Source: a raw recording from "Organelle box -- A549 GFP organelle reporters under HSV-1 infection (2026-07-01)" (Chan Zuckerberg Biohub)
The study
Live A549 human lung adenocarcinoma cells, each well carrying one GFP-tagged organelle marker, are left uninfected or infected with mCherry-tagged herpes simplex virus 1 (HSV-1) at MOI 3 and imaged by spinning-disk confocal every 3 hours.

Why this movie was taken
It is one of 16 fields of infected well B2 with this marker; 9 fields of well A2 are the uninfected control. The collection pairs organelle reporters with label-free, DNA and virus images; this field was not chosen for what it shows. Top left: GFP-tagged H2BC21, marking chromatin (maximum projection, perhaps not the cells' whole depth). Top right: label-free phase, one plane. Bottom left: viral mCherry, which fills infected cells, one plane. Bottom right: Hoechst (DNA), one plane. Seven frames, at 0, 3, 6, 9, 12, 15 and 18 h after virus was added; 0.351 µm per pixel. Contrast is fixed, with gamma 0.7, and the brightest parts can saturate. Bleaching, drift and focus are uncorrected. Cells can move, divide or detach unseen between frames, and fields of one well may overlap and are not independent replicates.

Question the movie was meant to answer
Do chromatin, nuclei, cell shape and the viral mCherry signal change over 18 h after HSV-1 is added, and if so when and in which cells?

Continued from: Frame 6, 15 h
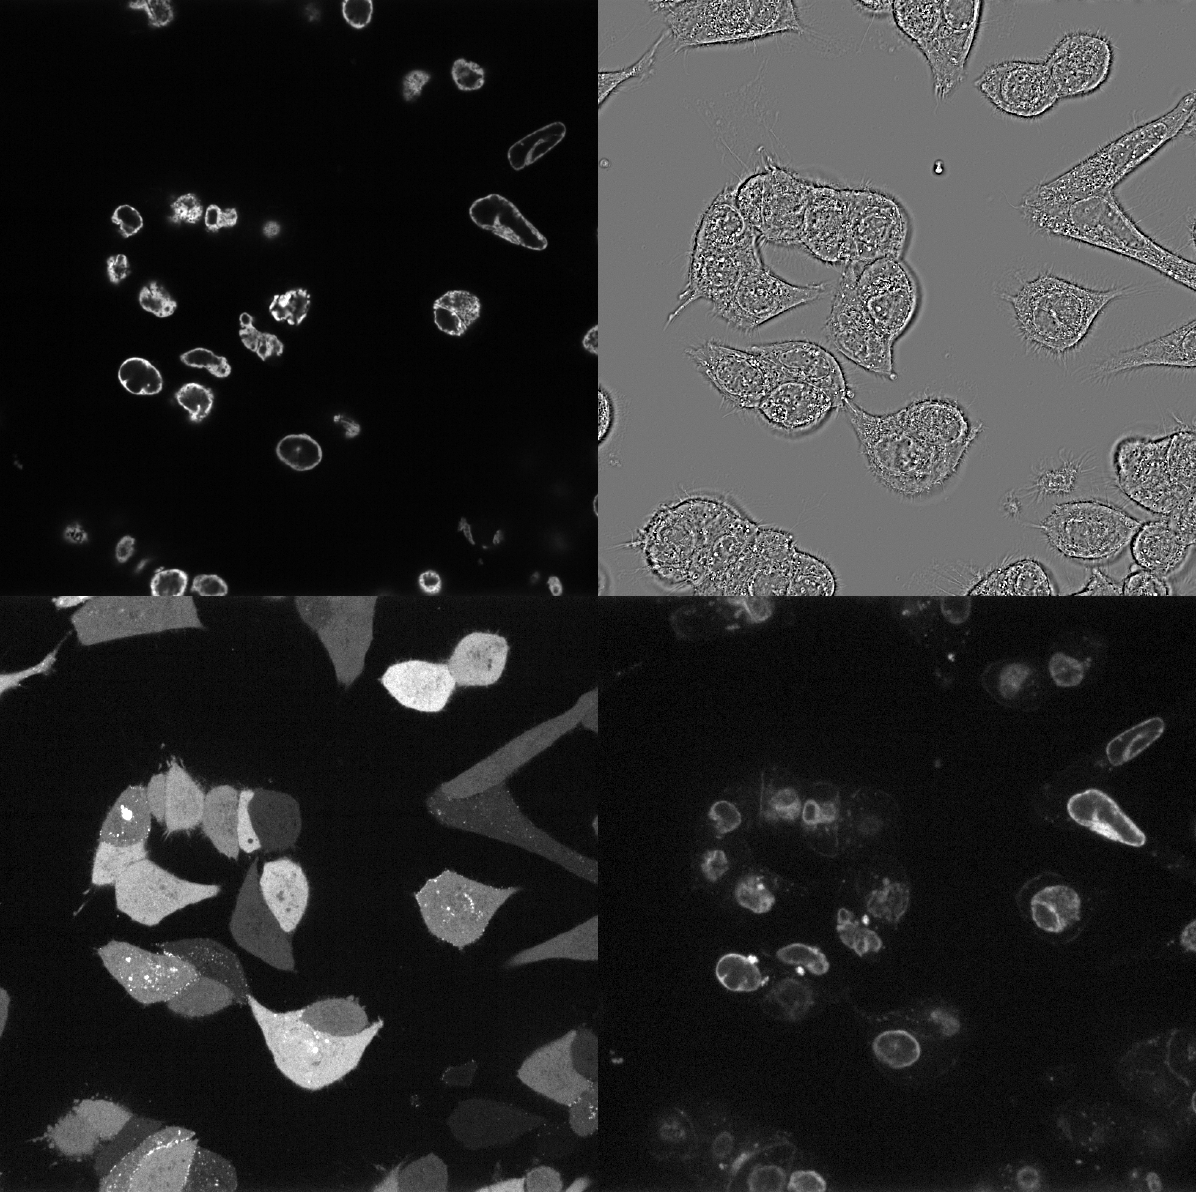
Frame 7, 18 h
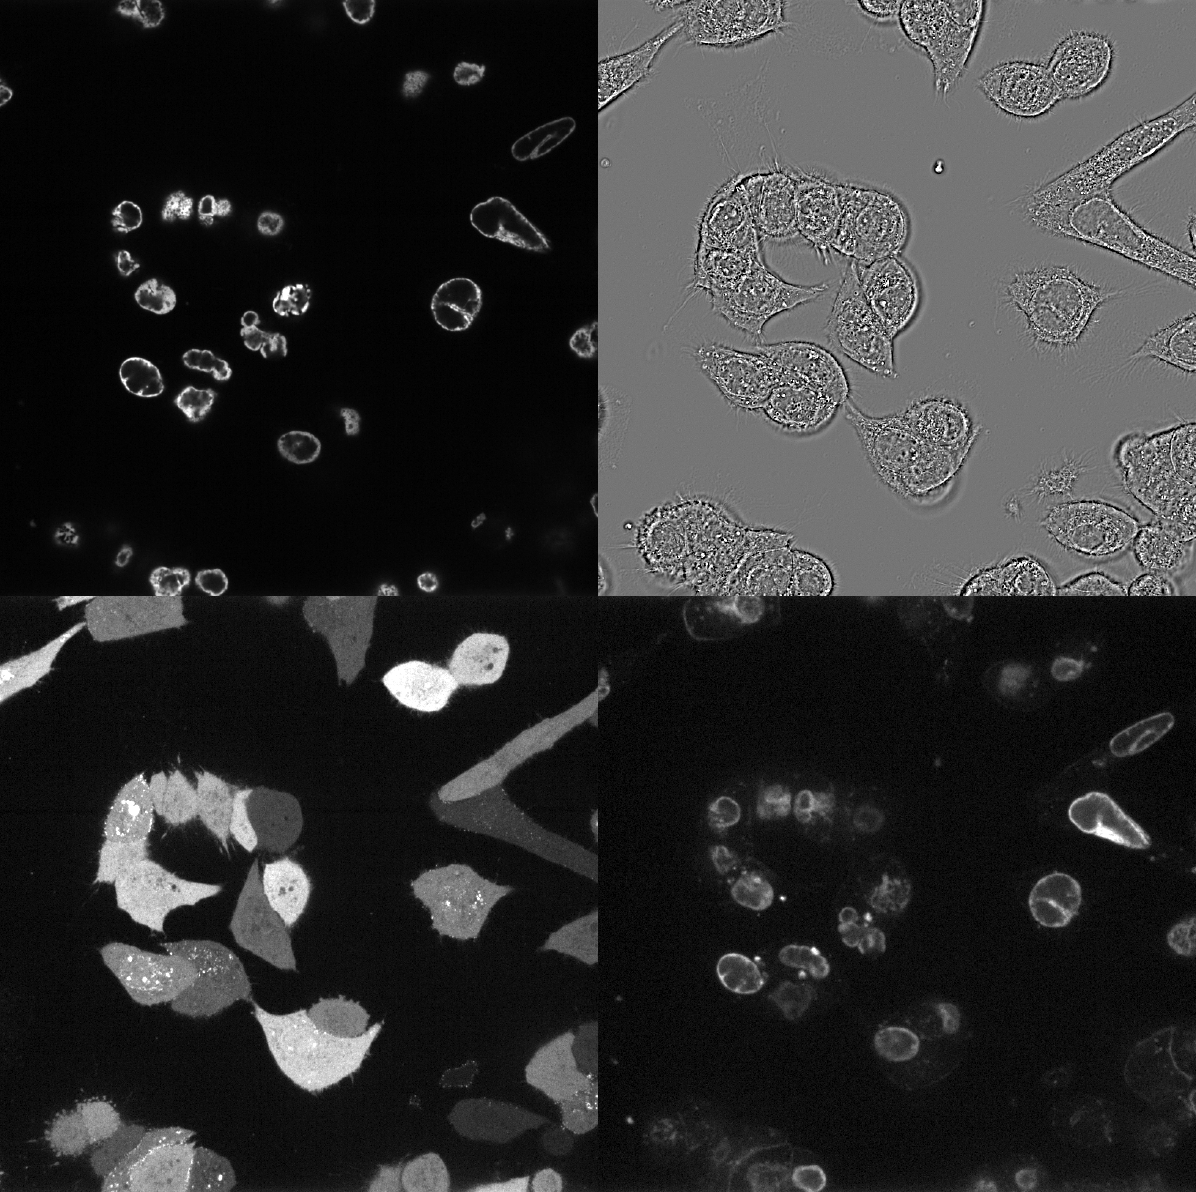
Two infected neighbours in the island may have fused, while late infection otherwise proceeds without clear lysis. At 15 h the puncta-bearing cell met a neighbour about twice as bright at a sharp mCherry border. That border is now gone: the fainter half has doubled to match its neighbour, which has not changed. Mixing alone would have left both at an intermediate level, so fusion would also need continued synthesis in the merged cell, which is plausible because most other cells brightened. Their two nuclei remain separate, and the puncta stay mostly in the formerly fainter half. HSV-1 glycoproteins can drive such fusion in other work [PMC10892784]. The fainter cell could simply have caught up, having already risen about fivefold over the previous interval, and other island neighbours that differed at 15 h have also drawn level. Sharp borders persist elsewhere, including beside the faint round cell, so fusion is not general.

The isolated cell's nucleus has enlarged by about a quarter in imaged area, and its irregular chromatin has become a thin H2B and Hoechst rim. One bridge still divides the interior into two large cavities, so compartments can keep growing without fully merging. Both elongated cells keep hollow nuclei, yet one remains faint in mCherry, so advanced remodelling still does not require strong reporter signal.

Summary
HSV-1 uses the host nucleus to express and copy its genome, and these A549 cells reorganise around that work. At 0 h they are spread, mCherry-dark and evenly filled with H2B and Hoechst. By 3 h they contract, almost all still without detectable mCherry, and small H2B-poor holes appear in some nuclei. At 6 h about a dozen cells express mCherry, median imaged nuclear area has halved, and several nuclei have large cavities rimmed by host chromatin, probably viral replication compartments. By 9 h most cells are positive but unequal, and some cavities have grown or merged. From 12 to 15 h nuclei that had stayed filled also hollow, including in cells with little mCherry, while some contracted cells spread again and one rounded cell probably detaches. By 18 h thin chromatin rims are common, but several nuclei stay lobed, clumped or crossed by strands. Two neighbours may have fused, and no cell clearly lyses, so host architecture is rebuilt well before cells visibly break open.

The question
Yes, all four change. Cells contract and many nuclei become narrower or lobed by 3 h; mCherry appears clearly by 6 h, reaches most cells by 9 h and keeps rising in nearly all. Chromatin retreats to rims from 6 h in early cells and by 12–15 h in the elongated and lower-edge cells. Some shrunken nuclei later enlarge, and contraction partly reverses from 12 h. Three uninfected fields do none of this: over 18 h they stay mCherry-dark, keep nuclear size and filled chromatin, divide and close their gaps. Two other fields of the infected well also contract, hollow their nuclei and gain mCherry, though contraction at 3 h is weaker in one. Contraction and rims are therefore specific to the infected well and probably viral, but with one well of each kind an effect of the inoculum is not excluded. Three-hour gaps, drift and nuclei outside the imaged depth limit tracking, and raised, rounded nuclei can look smaller than they are.

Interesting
1. Nuclear remodelling and mCherry are uncoupled. The elongated cells are hollow by 12 h with weak mCherry, a tenth to a quarter of that in bright cells, and one stays faint at 18 h. Slow maturation, weak reporter expression or few expressed genomes could explain this. I am fairly sure of the mismatch, not the cause. Staining ICP4 and ICP8 and counting viral genomes by FISH in the same cells would test it.

2. Two island neighbours may have fused between 15 and 18 h: their sharp mCherry border vanished with nuclei still separate. However, the fainter cell doubled to its neighbour's unchanged level rather than both meeting in between, so fusion would need continued synthesis, and independent catching up remains possible. Viral glycoproteins could drive fusion. Confidence is low to moderate. Minute-scale imaging with a membrane marker, photobleaching one half, and gB-null virus would test it.

3. Contraction precedes mCherry in most cells and partly reverses, so rounding need not mean death. Uninfected cells do not contract, which points to entry signalling, early viral proteins or the inoculum. I am confident of the sequence and of its absence from the uninfected fields, less so of the cause. Mock and UV-inactivated inocula, with actin and adhesion imaging from the first hour, would separate these.

